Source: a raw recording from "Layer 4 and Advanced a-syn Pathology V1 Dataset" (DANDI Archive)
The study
Alpha-synuclein preformed fibrils, which seed Lewy-like aggregates, were injected into mouse primary visual cortex (V1), and neuronal calcium was later imaged there in vivo. Thy1-jRGECO1a mice represent the advanced stage (11-13 months after injection).

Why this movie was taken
It is one of many runs, spontaneous or with visual stimulation, collected to follow neuronal activity; it was not chosen for what it shows. It is live mouse 1160, 12 months after injection; whether it received fibrils or was a control is not stated. The run is labelled DG, read as drifting gratings; stimulus times are not stored. Two-photon imaging of jRGECO1a, a red calcium indicator in excitatory neurons that brightens when they fire; it does not label aggregates. Left: fluorescence, fixed contrast. Right: same field, dF/F above each pixel's 30th percentile in this clip, 0% (black) to +44% (white); fine speckle is noise, embossed edges are tissue motion. The clip covers 59.6 s of a longer run (raw frames 354-953 of 1500, 10 per s), four averaged per frame (0.4 s), rigidly aligned and smoothed in time and space, so brief or faint events are blunted. No bleaching correction. Scale not recorded; the picture may be rotated or mirrored.

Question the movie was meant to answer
Which cells, if any, change in calcium signal during the visual stimulation run, when, and where in the field?

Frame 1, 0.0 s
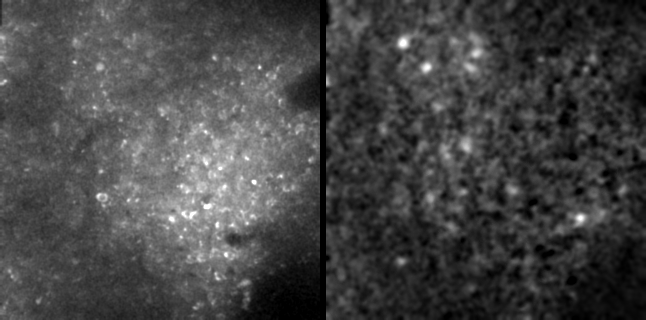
These are excitatory neurons of mouse primary visual cortex, expressing jRGECO1a under the Thy1 promoter. When one fires, voltage-gated channels admit calcium, the indicator brightens within tens of milliseconds, and the signal fades as calcium is pumped out, with a half-decay of only 0.1-0.2 s after visual responses in other Thy1-jRGECO1a mice (PMC6181368). Averaging stretches that here, so a signal held for a second or more probably means continued spiking. In healthy V1, many such cells prefer particular grating orientations and directions, so drifting gratings should recruit changing, sparse subsets. The experiment asks whether that recruitment survives long-term alpha-synuclein pathology, although this animal's treatment is unknown and aggregates are unlabelled.

Activity is already sparse as the clip opens. A few soma-sized spots stand well above their own baselines: two strong ones and a weaker pair nearby in moderately labelled tissue, plus one near a dark hollow, probably a vessel, in the densely labelled patch. Most of the field stays near baseline. Resting brightness does not predict activity: the conspicuous ring-shaped cell, whose nucleus probably excludes indicator, is raised only modestly, and the brightest compact bodies show little rise. Some of those may be indicator accumulated in lysosomes, known for jRGECO1a (PMC4846379, PMC6181368), rather than high calcium. The active cells were raised before the clip began, so their onset is unseen, and with no stimulus times they could be grating-driven or spontaneous.

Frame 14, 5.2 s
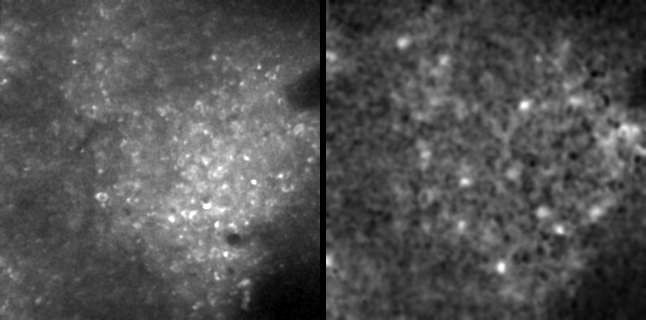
Different excitatory neurons take turns firing, mostly in brief bouts. The strong pair active at the start fell toward baseline within about a second; one of them fired again at 3.6-4.0 s, dipped by 4.8 s and is now rising a third time. In the dense patch, one cell flashed at 0.8 s and was quiet by 1.6 s, a soma bordering the dark hollow was strong at 1.6-2.0 s, and a cell to the left of the hollow peaked at 3.2 s. At 3.6 s another gave the largest response so far, conspicuous even in raw fluorescence, held it to about 4.4 s and is now near baseline, as expected when spiking stops and calcium is cleared. A cell above it rose at the same time, dipped and is up again, suggesting renewed firing, while a lower cell has climbed since 4.4 s and is still rising.

The overlap at 3.6 s could be shared drive, from a grating or internal activity; one coincidence cannot tell. The ragged brightening beside the large dark vessel is less secure: ring-like somata sharpen there, suggesting a focal shift. The broader haze rises without any loss of fine detail, so shared activity in the neuropil, the mesh of axons and dendrites between the somata, probably contributes.

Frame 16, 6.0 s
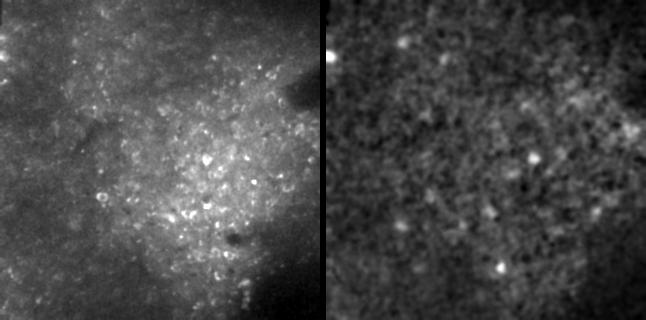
A new excitatory neuron joins in as several others fall silent. In the middle of the dense patch, a soma only faintly raised at 5.6 s stands out strongly at 6.0 s, and its raw fluorescence brightens too. An onset this quick fits a short burst letting calcium in faster than it is cleared.

The lower cell that was still rising at 5.2 s has now been strongly raised for 1.2 s, longer than most of the flashes before it, so it is probably still firing. Two cells in the upper part of the patch, bright at 5.6 s, have faded, as have some lower neighbours, while the reactivated sparse-tissue cell peaks at 5.6 s and is declining.

The haze and the ragged brightening beside the large vessel weaken together. The tissue stays sharp and steady through this step, so falling activity in the shared neuropil explains the thinning haze better than movement. The streaky rise among the bright lower bodies and the left-edge spot remain less secure than the new central response.

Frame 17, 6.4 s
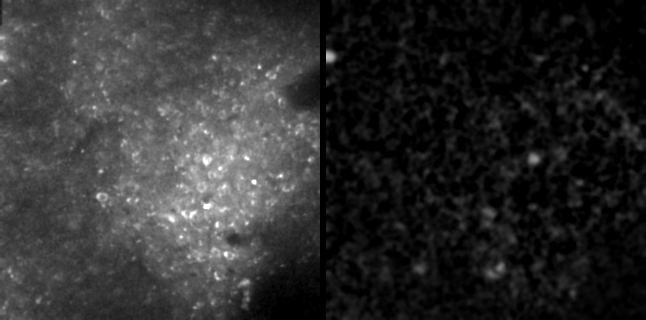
The field falls quiet, leaving only a few excitatory neurons clearly above baseline. The central soma that joined at 6.0 s dims, but its surroundings dim as well, so it keeps about three-quarters of its contrast. As jRGECO1a decays quickly, a few more spikes are probably slowing the decline. The lower cell loses about half of its contrast, suggesting that its longer bout is ending. A weaker spot beside it is now distinct, perhaps a neighbour's response, though it is too faint to call an onset.

The haze drops by about a tenth almost everywhere within 0.4 s, including in sparsely labelled tissue, while the inactive bright bodies keep the same sharpness and contrast. Refocusing or a dimmer image would have changed those bodies too, so a shared fall in neuropil activity is the better reading. Several weak spots outside the centre disappear with the haze, so they are doubtful as separate spiking. The left-edge spot fades but persists, still ambiguous beside the image border.

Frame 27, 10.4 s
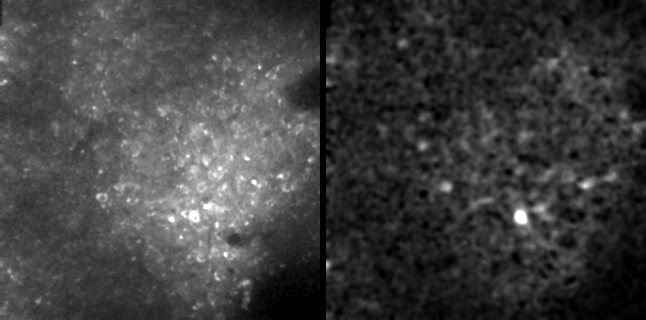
One excitatory neuron among the bright lower bodies fires increasingly hard and becomes the dominant response. Near baseline at 8.4 s, it is raised at 9.2 s, stronger at 9.6 s and at the top of the dF/F scale from 10.0 s, with raw fluorescence still gaining at 10.4 s. This climb over more than a second suggests repeated spikes adding calcium faster than it is cleared, unlike the quick onset at 6.0 s.

That earlier central cell loses its signal by 7.2 s, as nearly the whole field falls below its reference level, which could mask small responses. Two spots near and below the dark hollow appear at 8.0-8.4 s and fade by 9.2 s; another above the dominant neuron lasts through 9.6 s. A compact spot beside the ring-shaped cell stands out at 10.4 s.

The haze is fully back by 9.2 s, and the inactive bright bodies keep their contrast while it returns, so recovering neuropil activity is more likely than a change of focus. Two left-edge spots, an upper and a lower one, also return, but too close to the border to judge.

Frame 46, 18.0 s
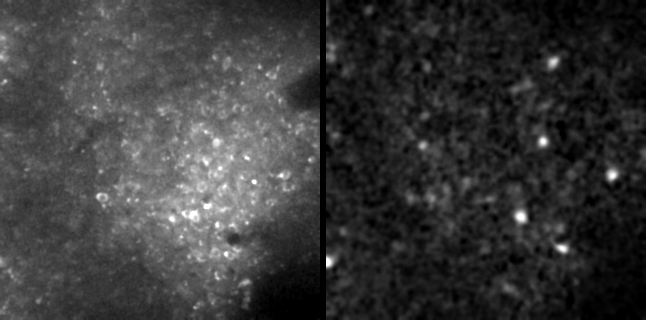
Excitatory neurons fire in groups, and the dominant lower cell fires in two separate bouts. That cell still saturates the dF/F scale at 11.6 s, is near baseline by 12.8 s and is clearly raised again by 17.6-18.0 s, as its raw fluorescence confirms. Full clearance between bouts points to renewed spiking, from a preferred grating returning or spontaneous bursting. The spot beside the ring-shaped cell saturates from 10.8 to about 12.0 s and has mostly faded by 12.8 s, a bout almost as strong.

A scattered set responds together at 14.8-15.2 s: the sparse-tissue cell seen at the start, two cells in the upper and left parts of the dense patch, a central one and one low in the patch. An upper-middle neuron then fires hard from 16.4 s, joined briefly by a cell nearer the large vessel at 16.8 s. At 17.6 s the dominant cell, an upper cell, a ring-like cell toward the right border and a soma below the dark hollow all rise within one 0.4 s step, while the upper-middle neuron is only starting to decay. So many onsets at once favour shared drive, though its source is unknown. The tissue is sharp, so these are probably real responses.

The lower left-edge spot stays bright for several seconds, unlike the upper one, so the two are separate.

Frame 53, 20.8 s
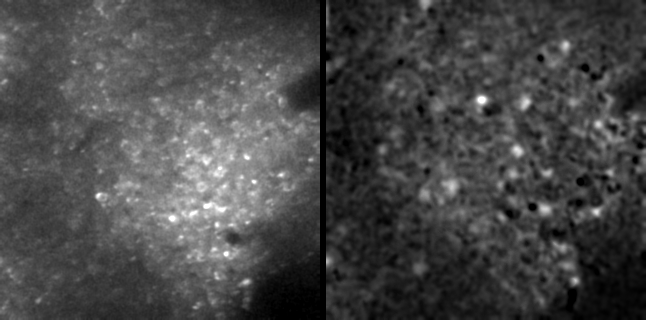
The bout seen at 18.0 s ends, and the neurons clear their calcium over about a second. The upper cell and its neighbour lower in the dense patch are nearly back to baseline by 18.8 s, whereas the dominant cell and the ring-like cell near the right border decay more slowly, presumably from larger calcium loads or a few late spikes. The haze falls too, so clearance may look faster than it was.

That lower neighbour rises again at 20.0 s and stays up through 20.4 s, probably a second short burst, though weaker and without stimulus times to explain it.

By 20.8 s tissue movement dominates: ring-like somata blur and bright bodies gain paired dark and bright flanks. The bright spot beside the dominant cell is therefore probably a displaced body, not renewed firing. The strongest new spot, building since 20.4 s in the upper patch, could be a response, but its dark flank makes it insecure. The left-edge spot survives the quiet phase and then dims during this movement, so its origin remains unresolved.

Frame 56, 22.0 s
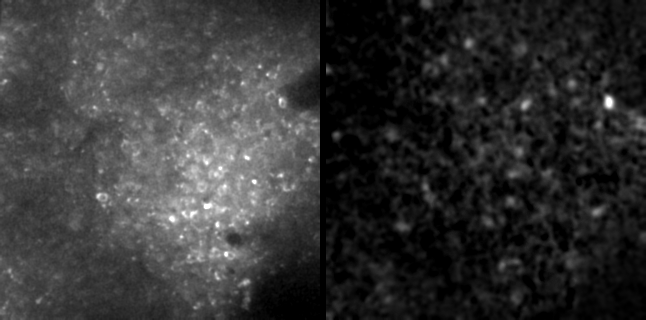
A ring-shaped excitatory neuron beside the large dark vessel fires as the tissue settles. Only slightly raised at 21.2 s, it is bright at 21.6 s and reaches the top of the dF/F scale by 22.0 s, with its soma clearly brighter in raw fluorescence. Its signal grows while the haze and paired flanks fade, so spiking is more likely than the displacement seen at 20.8 s, although returning focus may sharpen the ring and add to the rise.

The upper-patch spot in doubt at 20.8 s loses its brightness and dark flank together by 22.0 s, which favours movement, though calcium clearance at that pace is also possible. Its neighbour, without such a flank, stays strong through 21.6 s and then dims, a more convincing brief response. The bright spot beside the formerly dominant cell is nearly gone by 21.2 s, consistent with displacement. The elongated brightening toward the right border rises and fades beside the vessel, so it remains uncertain.

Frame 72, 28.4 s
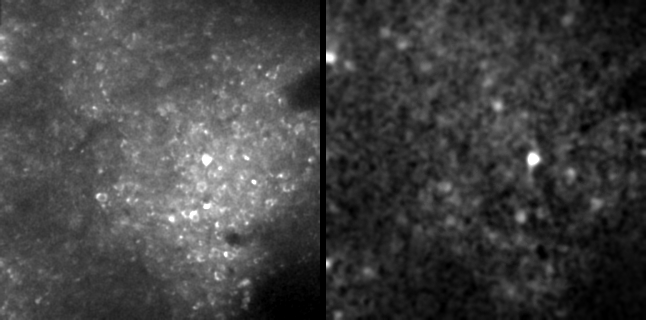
A single excitatory neuron in the middle of the dense patch, the same soma that joined at 6.0 s, now gives the strongest raw-fluorescence response among the frames compared here. Unremarkable at 27.2 s, by 28.4 s its soma tops the dF/F scale and shines as a compact, filled body. Calcium must have entered much faster than it was cleared, so a vigorous burst is likely. A faint streak below it may be a dendrite filling with calcium.

Before this, the ring-shaped cell beside the vessel is back near baseline by 23.2 s, consistent with a brief bout. The field then dips below reference, so weak responses could be hidden. The neighbouring soma that fired so strongly at 3.6 s responds again at 25.2-25.6 s, together with the lower cell of 5-6 s, and has faded by 26.4 s. Two neurons that fired together earlier thus do so again, which hints at a returning common input. The sparse-tissue cell active at the start is raised at 25.2-25.6 s and again at 27.2-28.0 s.

At 28.4 s a soma among the bright lower bodies also rises. The broad haze grows while the tissue stays sharp, so shared neuropil activity is likely. Bright spots at several left-edge sites are too near the border to read.

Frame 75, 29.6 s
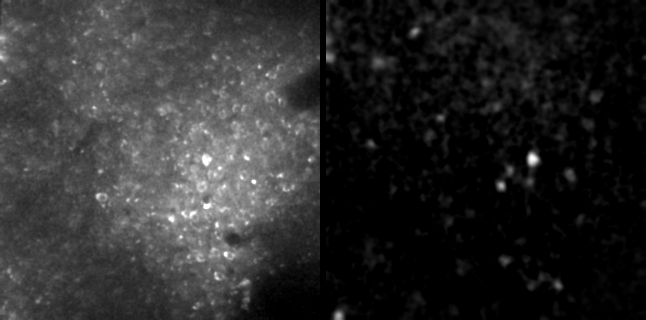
The strongly firing central neuron holds a large calcium load for about 0.8 s, then starts to clear it. Its soma tops the dF/F scale through 29.2 s and shrinks and dims slightly by 29.6 s, though the ceiling hides earlier changes. Given the indicator's quick decay, spiking probably continued for most of that time. The streak below it lengthens at 28.8 s, a fainter one appears above, and both weaken with the soma. This shared timing, without a dark flank, strengthens the dendrite reading: spikes travelling back into dendrites probably open calcium channels there.

Its lower-right neighbour peaks at 28.8 s and then fades. Another soma, to the lower left, appears at 29.2 s and persists at 29.6 s although the haze collapses, so a real response is likely. Three weaker upper cells fade with the haze and are less certain, and the rise among the bright lower bodies is already weaker by 28.8 s.

The haze falls first in the lower field, so it is not a uniform dimming. The inactive bright bodies stay sharp and keep their contrast, so a regional quieting of the neuropil fits better than tissue movement.

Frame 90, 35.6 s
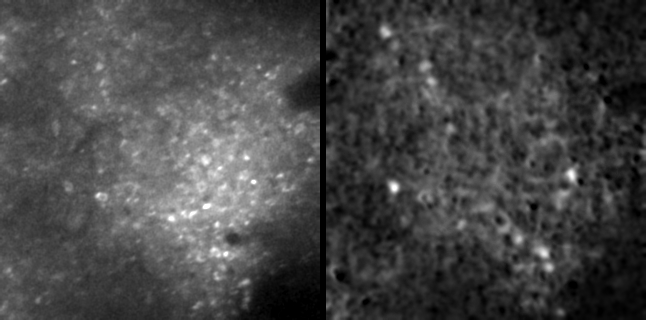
The vigorous central neuron finishes clearing its calcium, and firing passes to other cells. By 30.4 s its soma is only faintly raised. It and the streak below brighten slightly together at 31.6-32.0 s, perhaps a small second response, which supports a dendrite of the same cell. Both have lost their contrast by 32.8 s. Most of the field lies below reference at 30.4-31.6 s, so weak firing may be hidden.

A cell nearer the large vessel, the one active at 16.8 s, responds at 32.0-32.4 s. At 33.6 s several central neurons brighten weakly while the haze is thin, so a brief shared response is plausible. The clearest new response comes at 34.8-35.2 s, when the upper-middle neuron that was so active at 16.4-18.0 s fires again, visible in raw fluorescence, and then decays. The row of spots beside the dark hollow at 33.6 s follows an edge, so it is less certain.

By 35.6 s the tissue has shifted: ring-like somata blur, and the haze returns with dark pits at bright bodies. A soma left of the conspicuous ring-shaped cell becomes visible, but it may have entered focus rather than fired. The other bright spots, including those below the hollow, are equally insecure.

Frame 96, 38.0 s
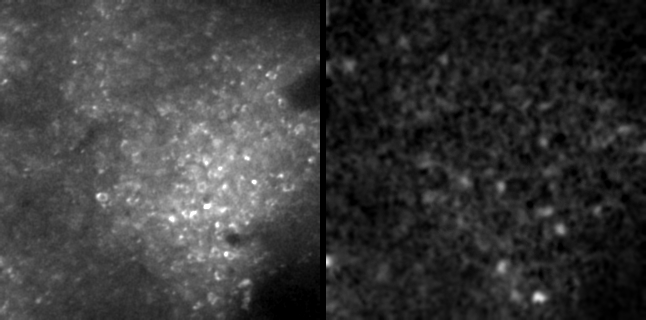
A small group of excitatory neurons just below the dark hollow probably fires together before activity passes to scattered cells in the dense patch. The group reaches the top of the dF/F scale at 36.0–36.4 s, with at least two somata plainly brighter in raw fluorescence, then falls through 36.8 s and is lost by 37.2 s. My earlier view that these spots were as insecure as the rest was too cautious, although focus may still have enlarged them. The soma left of the ring-shaped cell instead fades with the haze, favouring a passage through focus.

As the tissue sharpens, a central soma brightens briefly at 36.8 s. Another, to its lower left, appears at 37.2 s, peaks at 37.6 s and is clearing by 38.0 s, while a cell above follows a similar course. These brief responses against low haze are better candidates for spiking.

At 38.0 s the strongest spot lies low in the patch. It replaces one about a cell-width away, so a neighbour's firing or displacement is possible. The spot bordering the hollow is similarly uncertain.

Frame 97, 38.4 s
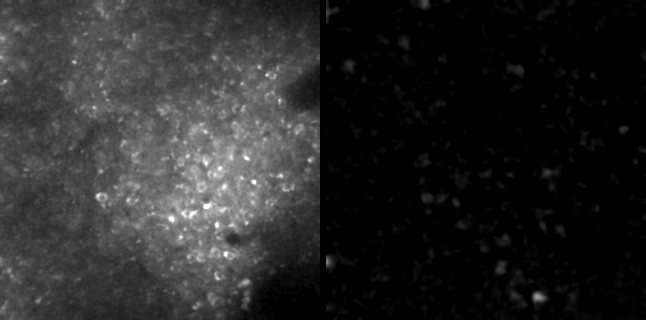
The field falls quiet again, and one excitatory neuron low in the dense patch is probably the only one still carrying a clear calcium load. Its spot stays in the same place at 38.4 s and dims by an amount not much greater than its surroundings. That persistence favours a firing soma beginning to clear its calcium over the displacement considered at 38.0 s, although its onset remains insecure.

The central cells that were already clearing lose nearly all their contrast. The soma to the left below the hollow, and the spot bordering it, drop more than the haze does, so falling calcium must add to the general dimming.

Nearly the whole field sinks to or below reference within 0.4 s, losing about 8% of its diffuse signal. The inactive bright bodies keep their sharpness and contrast, which a focus change or a dimmer image would not allow. The dip is therefore better read as the shared neuropil falling quiet together with the somata. In other mice, V1 neuropil responds to drifting gratings more reliably than single cells do (PMC5519560), so a pause in visual drive could produce it, though stimulus times are missing. The faint scattered patches left behind are too weak to count as new firing.

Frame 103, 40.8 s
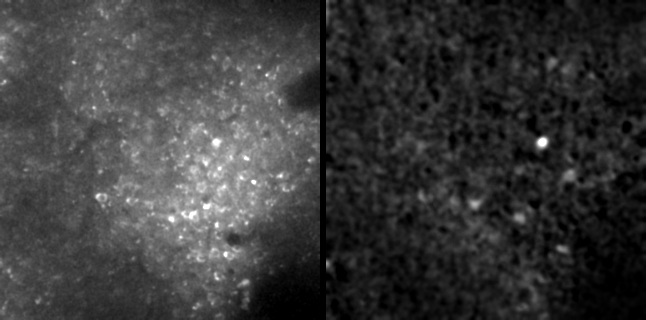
The upper-middle neuron of the dense patch, already active at 16.4-18.0, 34.8 and 37.6 s, fires strongly again after a near-silent stretch. Its soma is only faintly raised at 40.0 s, tops the dF/F scale by 40.4 s and stays there at 40.8 s, shining in raw fluorescence as a compact body where none stood out at 38.4 s. Calcium probably entered in a rapid burst, with further spikes holding it high. The soma rises far above the returning haze and stays in place, so displacement is unlikely. Repeated bouts in one cell suit a preferred stimulus coming round, but spontaneous bursting would look alike.

A neighbour just above and to its left brightens weakly first, at 39.6-40.0 s, then fades into the haze, perhaps a smaller, separate response.

Nearly the whole field stays below reference from 38.8 to 40.0 s, which could hide weak firing. The low cell loses almost all its contrast by 38.8 s, too abruptly to separate clearance from that dip. The haze then returns even in sparse tissue without any change in sharpness, so shared neuropil activity is the likelier source. Spots strengthening with it, among the bright lower bodies and beside the hollow, are weaker but may be real.

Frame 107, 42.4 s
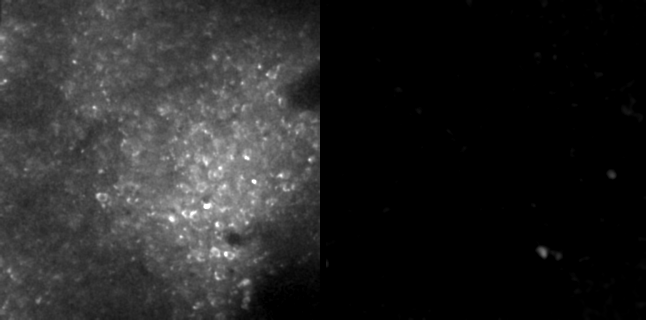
Firing passes from the upper-middle neuron to a cell toward the right border, then probably to the group below the dark hollow. The upper-middle soma dims by 41.2 s, is only faint at 41.6 s and lost by 42.0 s. Much of this fall precedes the drop in haze, so it reflects calcium clearance after the burst.

The right-hand cell, the ring-like one active at 18.0 s, appears at 41.2 s, tops the dF/F scale at 41.6 s with brighter raw fluorescence, and stays strong at 42.0 s as the haze thins, making spiking likely. The dominant lower cell of 10-18 s and the upper cell of 18.0 s rise more weakly at 40.8-41.6 s. Much of the group seen at 17.6-18.0 s is thus active again, as a common input would explain. A neighbour to the left of the right-hand cell rises alongside but weakens sooner, perhaps a smaller response.

At 42.4 s nearly the whole field is below reference, yet the right-hand cell remains faintly raised, still clearing calcium. Two somata below the hollow rise against that dip, one barely visible at 42.0 s, and look brighter in raw fluorescence. Renewed firing of the group active at 36 s is plausible. Spots along the hollow's upper border and the left edge fade with the haze and remain insecure.

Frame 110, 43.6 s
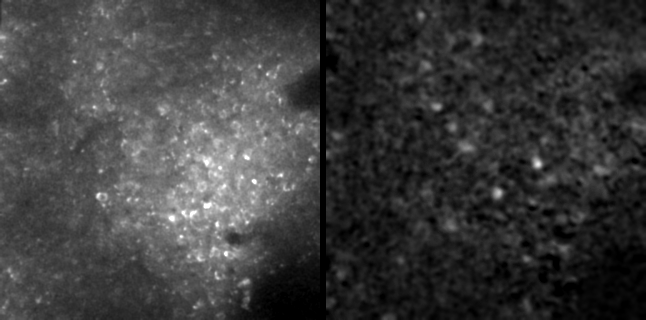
Firing below the dark hollow ends, and two excitatory neurons in the middle of the dense patch probably take over. The group's calcium signal weakens by 42.8 s and is lost by 43.2 s even as the surrounding haze starts to rise, so calcium clearance after a brief bout fits better than a general dimming. The right-hand cell has already lost its contrast by 42.8 s, completing the decay noted earlier.

Of the two central somata, the lower left one appears at 43.2 s and strengthens in place by 43.6 s. The upper right one goes from barely raised to the brightest in the field over the same step. The lower is the safer response. The upper borders a brightly labelled body, so a slight shift could exaggerate its rise.

The haze returns even in sparse tissue while the tissue stays sharp, so neuropil activity probably returns with the somata. A small tissue shift accounts for the dark pits near the hollow. The weaker spots up and left of this pair grow with the haze and remain uncertain.

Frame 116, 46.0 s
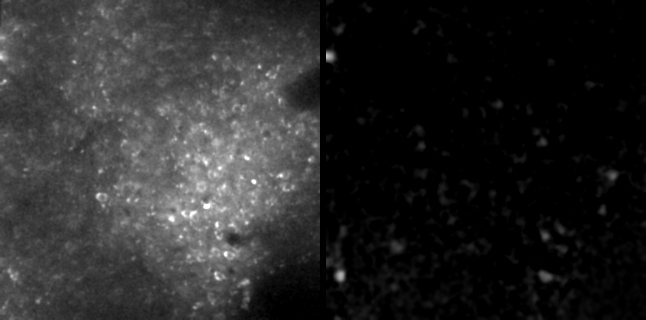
Firing passes through several excitatory neurons in the dense patch and then fades out. The two central somata stay raised through 44.0 s, dim by 44.4 s and are nearly lost by 44.8 s while the haze is still up, so calcium clearance after short bursts fits. The upper one's lasting about as long as its partner makes spiking likelier than at 43.6 s.

Its upper-right neighbour, the upper-middle neuron of 40.4 s, is faint at first and peaks weakly at 44.4-44.8 s, and a cell farther right is raised at 44.8-45.2 s. This staggered order could reflect changing drive or independent firing. Two upper somata, one toward the large vessel, stand out at 45.2 s as the haze thins, making brief responses plausible.

A soma below the hollow, the one active at 8.4 s, strengthens by 45.6 s and outlasts the dimming at 46.0 s, probably renewed firing. A spot just inside the lower left edge builds over a second against falling haze, favouring calcium entry, although another spot brightens at the image border itself. The upper field darkens most while the tissue stays sharp, so regional neuropil quieting fits better than movement.

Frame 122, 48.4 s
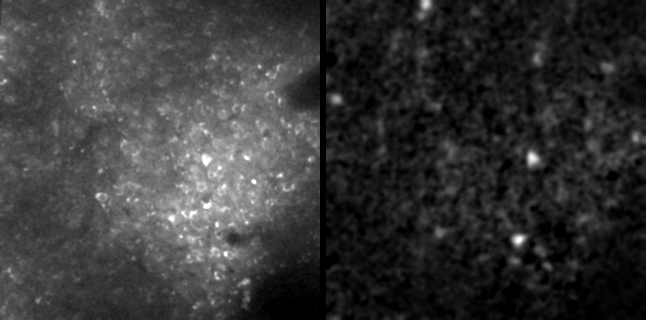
Two excitatory neurons emerge strongly from another near-silent stretch. One is the central neuron that fired so vigorously at 28.4 s: faint at 47.6 s, it nears the top of the dF/F scale by 48.0 s and stays there. Its soma shines in raw fluorescence as a filled body without a dark flank, so a vigorous burst is likely. The second, left of the dark hollow and also active at 3.2 s, builds from 47.6 to 48.4 s, suggesting continued spiking. A weaker cell below it rises earlier, then fades as the haze grows, as a separate, brief response would.

From 46.4 to 47.2 s nearly the whole field lies below reference although somata stay sharp, so weak activity may be hidden and the neuropil is probably quiet too. A soma between the ring-shaped cell and the bright lower bodies still shows faintly, perhaps a small response.

The haze then returns even in sparse tissue without loss of sharpness, as resumed neuropil activity would produce. Vertical streaks suggest that a little movement is added. At the left edge, the bright body seen at 46.0 s disappears and leaves a dark pit, favouring displacement there.

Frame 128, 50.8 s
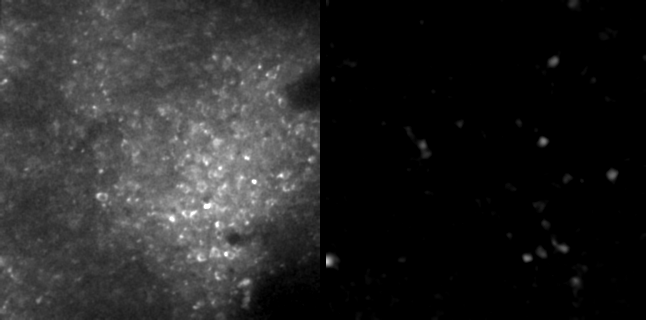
The two neurons firing at 48.4 s shut off at different times, and a third takes over beside the first. The mid-patch soma dims sharply by 48.8 s and is lost by 49.2 s, so its burst was short. The cell left of the dark hollow stays near the top of the dF/F scale through 49.2 s, then drops to a trace by 49.6 s while the haze rises, so calcium clearance after a longer bout fits better than dimming.

The third soma, lower right of the first, is faint at 49.2 s and near saturation at 49.6-50.0 s, with brighter raw fluorescence. It is the neuron that fired strongly at 3.6 and 25.2 s. It borders a bright body, but its steady position favours spiking. A weaker cell to its left follows the same course, perhaps through shared drive.

As the field sinks below reference at 50.4-50.8 s, both fade and a different group rises against the dip: the upper-middle neuron, an upper cell, the ring-like cell toward the right border and the spot below the hollow. These are the cells that fired together at 17.6-18.0 s, now weaker. A return of the same combination favours a common input over independent bursts. The lower left-edge spot could still reflect movement.

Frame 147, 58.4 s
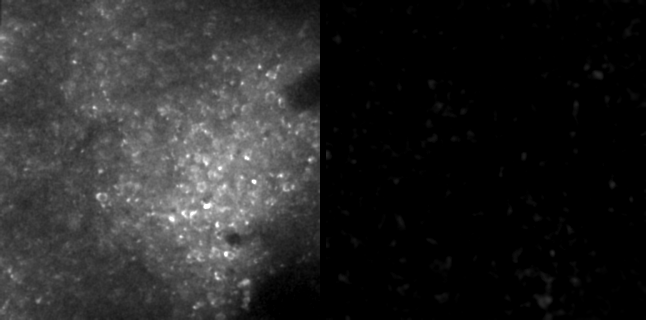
After a weak stretch, several excitatory neurons in the right half of the dense patch probably fire together. Most cells active at 50.8 s have lost their signal by 52.0 s although the haze has risen slightly, so calcium clearance fits better than dimming. One soma of the group below the hollow instead brightens at 51.2 s, when the rest of the field is darkest, so it is probably firing. From 52.0 to 54.4 s no soma within the patch stands out strongly.

A soma in sparse upper-left tissue responds at 55.2-55.6 s, and at 56.0 s modest spots are scattered from there to below the hollow. By 56.8-57.2 s a largely different set has replaced them: one strong soma below and left of the large vessel, the same cell as at 16.8 s, a central cluster of three that includes the vigorous neuron of 28.4 s, and a cell farther down. The strong soma and parts of the cluster also brighten in raw fluorescence. The haze is thickest around them while the tissue stays sharp, pointing to local neuropil activity and shared drive.

All are nearly gone by 58.4 s, as after short bouts, but the whole field again dips below reference, exaggerating the fall. At the left edge a lower spot fades by 51.2 s and a separate upper one shows at 52.0 s; both remain unreadable so near the border.

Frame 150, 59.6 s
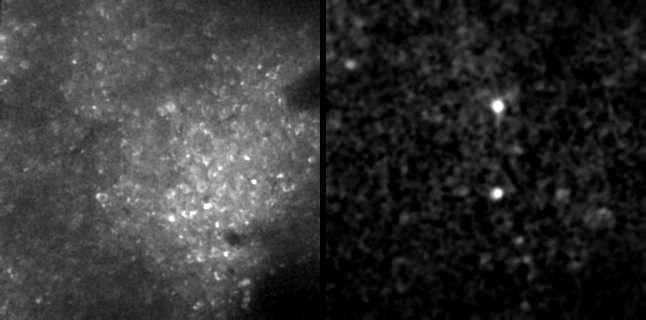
Two excitatory neurons fire strongly out of the quiet phase, and the clip ends before either clears its calcium. The first, just above the bright lower bodies, emerges at 58.8 s while the field is still dark, nears the top of the dF/F scale by 59.2 s and holds there. The second, at the upper-left margin of the dense patch, is moderate at 59.2 s and saturates by 59.6 s, its soma now clearly brighter in raw fluorescence. Both stay in place without dark flanks, so spiking fits better than displacement. A faint streak below the second may be a dendrite filling with calcium.

A weaker cell to the right of the first peaks at 59.2 s and is fading, while a spot in sparse upper-left tissue strengthens, probably a smaller response. The general rise is grainy and field-wide, so the faintest spots are insecure. The staggered onsets could reflect changing visual drive or independent firing.

